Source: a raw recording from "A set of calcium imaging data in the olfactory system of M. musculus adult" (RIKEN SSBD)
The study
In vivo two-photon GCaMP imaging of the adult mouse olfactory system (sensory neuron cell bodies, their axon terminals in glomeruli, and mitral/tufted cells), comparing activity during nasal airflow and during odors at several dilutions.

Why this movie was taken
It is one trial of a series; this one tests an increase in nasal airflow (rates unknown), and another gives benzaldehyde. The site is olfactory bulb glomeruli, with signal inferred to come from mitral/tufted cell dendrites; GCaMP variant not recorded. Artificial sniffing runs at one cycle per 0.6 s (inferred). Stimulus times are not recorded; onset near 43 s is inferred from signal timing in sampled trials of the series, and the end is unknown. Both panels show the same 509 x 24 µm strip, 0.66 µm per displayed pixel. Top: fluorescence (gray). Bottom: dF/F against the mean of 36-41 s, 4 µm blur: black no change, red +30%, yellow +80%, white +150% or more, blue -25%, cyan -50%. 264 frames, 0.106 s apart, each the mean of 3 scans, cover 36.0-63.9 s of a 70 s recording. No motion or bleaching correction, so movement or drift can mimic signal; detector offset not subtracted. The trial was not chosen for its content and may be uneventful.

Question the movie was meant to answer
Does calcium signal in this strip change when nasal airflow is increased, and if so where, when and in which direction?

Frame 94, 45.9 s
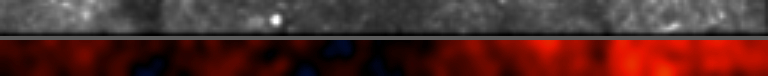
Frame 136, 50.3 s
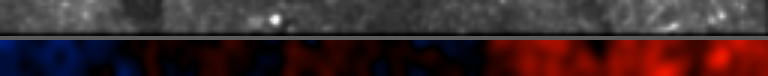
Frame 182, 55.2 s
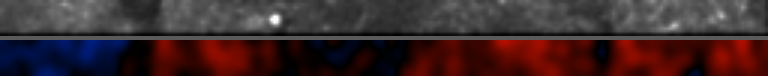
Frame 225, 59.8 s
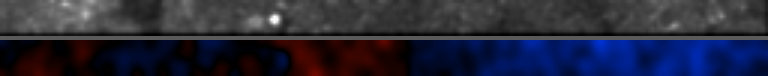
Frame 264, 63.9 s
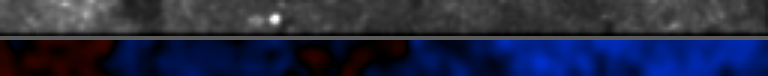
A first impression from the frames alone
The least responsive stretch on the far side of the gap becomes active after the airflow response ends. Tissue beyond the bright spot rose less than 10% at onset and hovered around baseline during the plateau. After the far zones switch off it rises to nearly 10% at 57.4-58.6 s. It is above its mean in most sampled frames to 63.1 s while the far zones sit below theirs. Its borders are fairly sharp, and at 61.5 s it is raised while tissue on both flanks is below baseline, which a simple one-way tilt would not produce. It could be one glomerulus with an off-response: release from lateral inhibition when the responding glomeruli fall silent, or sensory input that prefers lower flow. The frames show the rise; the mechanism is inference.

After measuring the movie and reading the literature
One glomerulus-sized patch brightens late, after the response
In a mouse olfactory bulb, one patch that barely responded to stronger nasal airflow brightened by about 10% for a few seconds after its neighbors fell silent, and the same patch brightened by over 50% a few seconds after a benzaldehyde response ended, but with one trial of each stimulus we cannot say that the stimulus ending caused it.

What is missing first: there is one airflow trial, no record of when flow fell, no no-stimulus trial and no reference dye. That the end of airflow caused the rise is therefore untested. The collapse of the evoked response, near 55.3-57 s, stands in for offset.

When airflow is raised, the far half of this bulb strip brightens by about 75%, with ripples at the 0.60 s sniff period. The patch beyond the bright cell rises about 11% at onset and about 3% during the plateau. As the far zones drop to about 15% below baseline, the patch climbs to 12% and decays to 2% by 63.8 s. All 13 sniff cycles after 56.2 s exceed its pre-stimulus maximum, and 8 of 13 exceed its plateau maximum. The reader's observation holds.

Lateral drift cannot make it: a half-pixel shift changes the patch by 0.13%. Averaging three scans and smoothing would blunt, not create, a rise lasting several seconds, and strip borders are kept. The dF/F baseline is just 5 s long, but the gray panel, which needs no baseline, yields the same rise. Both panels come from one raw recording, so axial motion and blood volume remain open. The excerpt ends at 63.9 s, so the odor rise is cut off.

The benzaldehyde trial is the only other movie. Its field aligns to one pixel. There the patch responds at about 20%, sits near -4% for about 3 s after the response ends, then climbs to 58-60% within nearly the same borders. Neighboring zone M stays 10-25% below baseline throughout. So the patch rose late in 2 of 2 trials, with unequal latency, size and decay.

Against my reading: the left zone also rises late in 2 of 2 trials (about 6%), and smaller late rises appear in B in airflow and F1 and F2 in odor. The airflow rise is no larger than the patch's own onset response. These support slow spontaneous activity as a serious rival.

Mechanism is inference. Immediate release from lateral inhibition fits poorly: cycle means never fell clearly below baseline during either stimulus, and the odor lag exceeds 3 s. A raised floor under the sniff ripples suggests a largely tonic, delayed rebound.

The nearest paper I opened, PMC3578271, shows odor off-responses in juxtaglomerular neurons and varied duration to prove it; PMC4219419 mentions them in mitral cells. What may be new is a patch-wide late rise after an odorless airflow step, in one trial. The probable source paper, cited in a check, could not be read.

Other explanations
1) Spontaneous or state-related slow activity falling after offset by chance (about 28%). For: 1 trial per stimulus, unequal latencies, A rises late in 2 of 2 trials (6.6% and 6.1%), small late rises in B, F1, F2 in single trials. Against: T never exceeded 2.5% in the 7 s before stimulus in either trial.
2) Sensory input that prefers lower flow (about 8%). For: T's sniff-locked amplitude after offset (3.9%) is above baseline (1.7%). Against: flow presumably returns to the earlier rate, where T was quiet; the rise decays. Flow was not recorded, so an undershoot is possible.
3) Residual odor or contaminant (about 6%). Could suit the late benzaldehyde rise; but M and B, the strong odor responders, stay below baseline, and no odor is labeled in the airflow trial.
4) Motion, focus, bleaching, blood volume, display or averaging (about 3%). Lateral shift is too small by about 80-fold in the airflow trial. In the odor trial drift reaches about 1.5 px but this accounts for only 0.4%, against 52%. Axial motion and blood volume need a reference dye and are untested.
5) Non-neuronal calcium: expression not recorded; sniff-locking favors a neuronal part, but the tonic part is not assigned.

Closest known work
Nearest opened: PMC3578271 (passages): juxtaglomerular neurons with OFF responses to odor whose latency follows stimulus duration. Same: calcium rise after stimulus end, glomerular layer, two-photon. Differs: single cells, synthetic dye, odor, duration varied (the test missing here).
PMC4219419 (passages): mitral cells occasionally show off-responses. Same: output neurons. Differs: cell bodies, odor.
PMC12506969 (passages): airflow activates the bulb; no match for 'offset' or 'post-stimulus'.
PMC3027679 (passages): rat mitral/tufted firing in deodorized air at steady flows; lower at low flow; no step-down response in passages read.
PMC11908152, PMC7335155, PMC10157098, PMC5890244, PMC8127944 (opened): no off-response in passages searched.
PMC6596515 (airflow patterns in the bulb): not available.
Left as possibly new: a glomerulus-wide late rise after an odorless airflow step, seen in 1 trial.

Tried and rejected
Lateral drift as cause: too small. Duplicate consecutive frames: none. Display scaling: the two panels agree, though both derive from the same raw frames. Purely sniff-locked increase: troughs rise too. Whole-strip brightness change or one-way tilt: borders and falling neighbors do not fit. T as the only late riser: rejected, A rises in both trials, B in airflow. Immediate disinhibition: does not fit the odor-trial lag.

